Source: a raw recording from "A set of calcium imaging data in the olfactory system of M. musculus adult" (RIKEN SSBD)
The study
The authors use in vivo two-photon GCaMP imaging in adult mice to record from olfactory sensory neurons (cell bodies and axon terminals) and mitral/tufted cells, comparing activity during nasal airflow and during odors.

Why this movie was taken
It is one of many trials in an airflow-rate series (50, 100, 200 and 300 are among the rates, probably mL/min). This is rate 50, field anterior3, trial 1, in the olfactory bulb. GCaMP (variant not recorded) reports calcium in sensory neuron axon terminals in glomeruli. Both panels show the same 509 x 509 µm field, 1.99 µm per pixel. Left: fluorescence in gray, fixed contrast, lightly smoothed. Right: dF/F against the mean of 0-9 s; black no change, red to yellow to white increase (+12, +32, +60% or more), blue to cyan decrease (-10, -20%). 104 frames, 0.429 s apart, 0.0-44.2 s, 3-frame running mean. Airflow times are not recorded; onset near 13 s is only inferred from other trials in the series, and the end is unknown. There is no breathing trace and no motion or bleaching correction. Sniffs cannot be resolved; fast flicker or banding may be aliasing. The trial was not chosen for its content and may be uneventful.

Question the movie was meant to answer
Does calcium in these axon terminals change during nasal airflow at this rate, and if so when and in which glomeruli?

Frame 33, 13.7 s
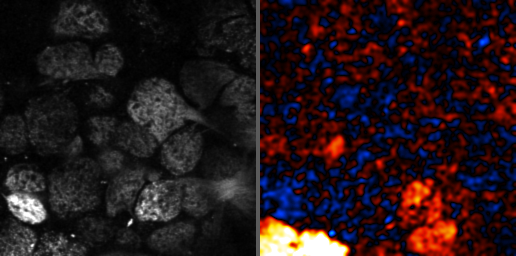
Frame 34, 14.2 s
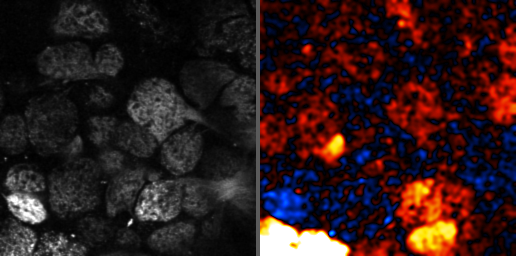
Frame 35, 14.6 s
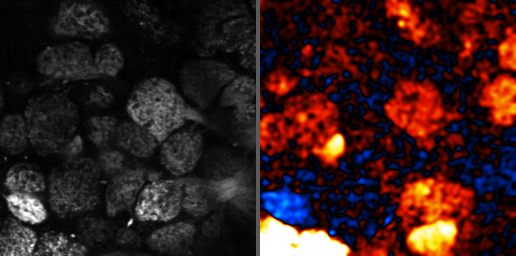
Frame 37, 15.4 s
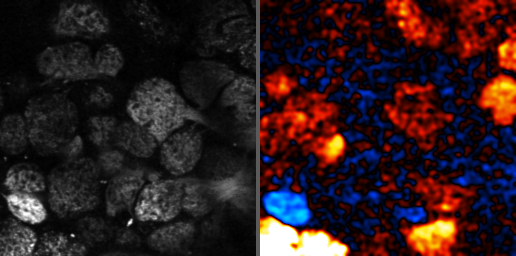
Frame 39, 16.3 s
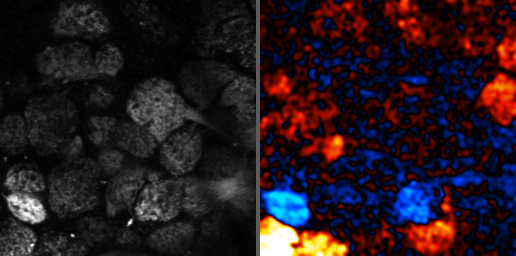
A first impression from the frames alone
Airflow-locked suppression of a sensory input with no earlier excitation. Seen: calcium in these axon terminals starts falling at about 13.7 s, within about a frame or two of the neighbours' rise. It deepens to about 20% below rest across the whole outline, holds until about 24 s, and recovers by about 30-35 s. The background predicts changes but not a sustained decrease. Earlier notes report the same dip in repeat trials and larger dips at higher rates. Established: GCaMP can only fall if resting calcium is above its floor, and many sensory neurons fire spontaneously. Inference: airflow silences these tonically active neurons or inhibits their terminals. This would make airflow a signed, receptor-specific signal. No earlier rise means feedback from the glomerulus's own burst is a poor cause.

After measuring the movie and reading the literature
Nasal airflow dims one bright smell-nerve cluster
In 6 of 6 recordings of one patch of a mouse's olfactory bulb, one bright cluster of smell-nerve endings lost 20 to 40% of its calcium-sensor glow at about the time air was passed through the nose, lost more at faster flow and then recovered, but whether moving air, removal of a lingering smell or inhibition in the brain causes this is untested.

What is missing comes first. This is one glomerulus in one field, presumably one mouse, with no flow log, blockers, cell-body recording, reference dye or odour-free control. The cause is untested, and 'airflow-locked' rests on timing inferred from neighbouring glomeruli.

The axon endings of one class of sensory neuron share a glomerulus, so its glow reports their average calcium. Many such neurons fire spontaneously (established; summarised), so the glow can fall. Here the brightest glomerulus does: at rate 50 it starts falling at about 13.7 s, reaches -22% at 18-24 s and is within 4% of rest by 32-36 s. Every quarter falls, texture is kept, and two large glomeruli and the nerve bundle stay near rest. Display saturation hides part of the dip, and averaging or choice of baseline could not have produced it.

It is present in 6 of 6 movies: about -21% at rate 50 (three trials), and -25, -30 and -41% in single trials at 100, 200 and 300. Recovery starts near 24.0 s, when a strongly driven neighbour falls fastest in 6 of 6. The grading is provisional: one trial per higher rate, unknown order, an 8% fall of the bundle at 100, and slow drift with a 0.5 px shift at 200 and 300.

Two findings narrow the first note. No earlier rise was resolved in 6 trials, but a brief one cannot be ruled out: a 10% burst decaying in 0.15 s would show as under 2% after the running mean. And the dip is not unique at low flow: 5 of 13 regions end below rest in this movie, 3 of the other 4 after an initial rise. At 200 and 300, only the bright one of 13 is below rest. That sign difference is its distinctive feature.

Mechanism stays open. Inhibition by neighbours fits their closeness and one-frame lead, but one neighbour fades from 178% to 22% while the dip deepens. Another stays active, so this is not excluded. Reduced firing in the nose is favoured at about 60%, but direct silencing by flow and clearance of a lingering odour predict the same dip; fall speed cannot separate them. A signed mechanical code is therefore not shown.

The nearest opened paper describes a resting activity map that permits decreases, but there nostril blockage lowers activity. Odour-evoked OSN decreases are known. What is left as new is a decrease with plain airflow in mouse terminals, unless the unread probable source (Iwata et al. 2017; its title was not found) already shows it; the file name points to its Figure 1D.

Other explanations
1. Washout of an ambient or stagnant odorant driving this receptor (about 30%). For: flow-locked, deeper with faster flow, receptor-specific. Against, weakly: the fitted fall is not faster at high rate (tau 1.2-2.3 s at 50-100, 3.0-3.5 s at 200-300), but indicator decay limits this and the high-rate fits do not plateau.
2. Direct flow effect, mechanical or by cooling or drying (about 30%). For: prompt onset, grading. Against: no independent test; the opened literature describes net excitation by flow.
3. Presynaptic inhibition from other glomeruli (about 25%). For: strongly driven neighbours abut it; those neighbours' drive and the dip both grow with rate; the neighbour leads by about one frame. Against: at rate 50 dim-right fades from 178% to 22% while the dip deepens from -16.6 to -22.6%; at 100 it stays at 130% with a dip of -25%; the upper neighbour, equally close to the bright one, rises at 200-300. Dim-left stays active, so not excluded.
4. Feedback after its own brief burst (about 8%, raised after the power test). For: 3 of the 4 other glomeruli that dip in the main movie rose first, and a 10% burst of 0.15 s would be hidden. Against: at 200-300, where bursts elsewhere grow, none appears here while the dip deepens.
5. Focus, motion, bleaching, blood absorption or pH (about 7% for the main part). Against: texture kept, in-plane shift at most 0.2 px at 50-100, recovery, sharp outline, opposite neighbours. z motion and pH cannot be tested.

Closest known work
Nearest opened: PMC13116878, awake mice, Twitch-2B. Same: resting glomerular activity is uneven, sustained partly by endogenous OSN firing and airflow, and said to permit graded decreases. Differs: blocking the nostril lowers activity (flow is net excitatory), clean air gave no significant change, the signal is not OSN-only, and no decrease at flow onset appears in the passages read.
PMC7335155 (opened): inhibitory OSN responses are detected more easily in glomeruli than somata; odours, not plain airflow. It cites Inagaki et al. 2020 on widespread OSN inhibition in vivo (not read).
PMC11021479 (opened): a subpopulation of OSNs decreases activity to odour mixtures; not airflow.
PMC3027679 (opened): flow rate alters rat bulb LFP and mitral/tufted activity; no OSN terminal decrease in passages read.
PMC9352350 (opened): odour maps of sensory input; nothing on airflow suppression in passages read.
PMC8691435 and PMC5676773 (abstracts only): clean-air glomerular patterns in honeybee; odour-evoked inhibition of tonic OSN firing in fly.
Left as new: a decrease in mouse OSN terminals at airflow without added odour, deeper at higher rate, in one glomerulus, subject to the unread source paper.

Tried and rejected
Saturation: hides rather than creates the dip. In-plane drift: at most 0.25 px in the main movie. Global dimming or bleaching: bundle and two large glomeruli stay near rest and the signal recovers; in 100_3 the bundle does fall 8%, so there part may be non-specific. Noise: dip about 17 baseline SDs, repeated 5 of 5.
Could the processing have made it? The 3-frame running mean, light smoothing and gamma cannot create a 10-s decrease confined to one outline; the choice of 0-9 s baseline is not the cause, since the post-flow baseline gives the same values. The running mean COULD hide a brief earlier rise and blurs onset by about one frame. The dip being unique at rate 50 was rejected (5 of 13 ROIs). Fall speed as a test of washout: inconclusive.

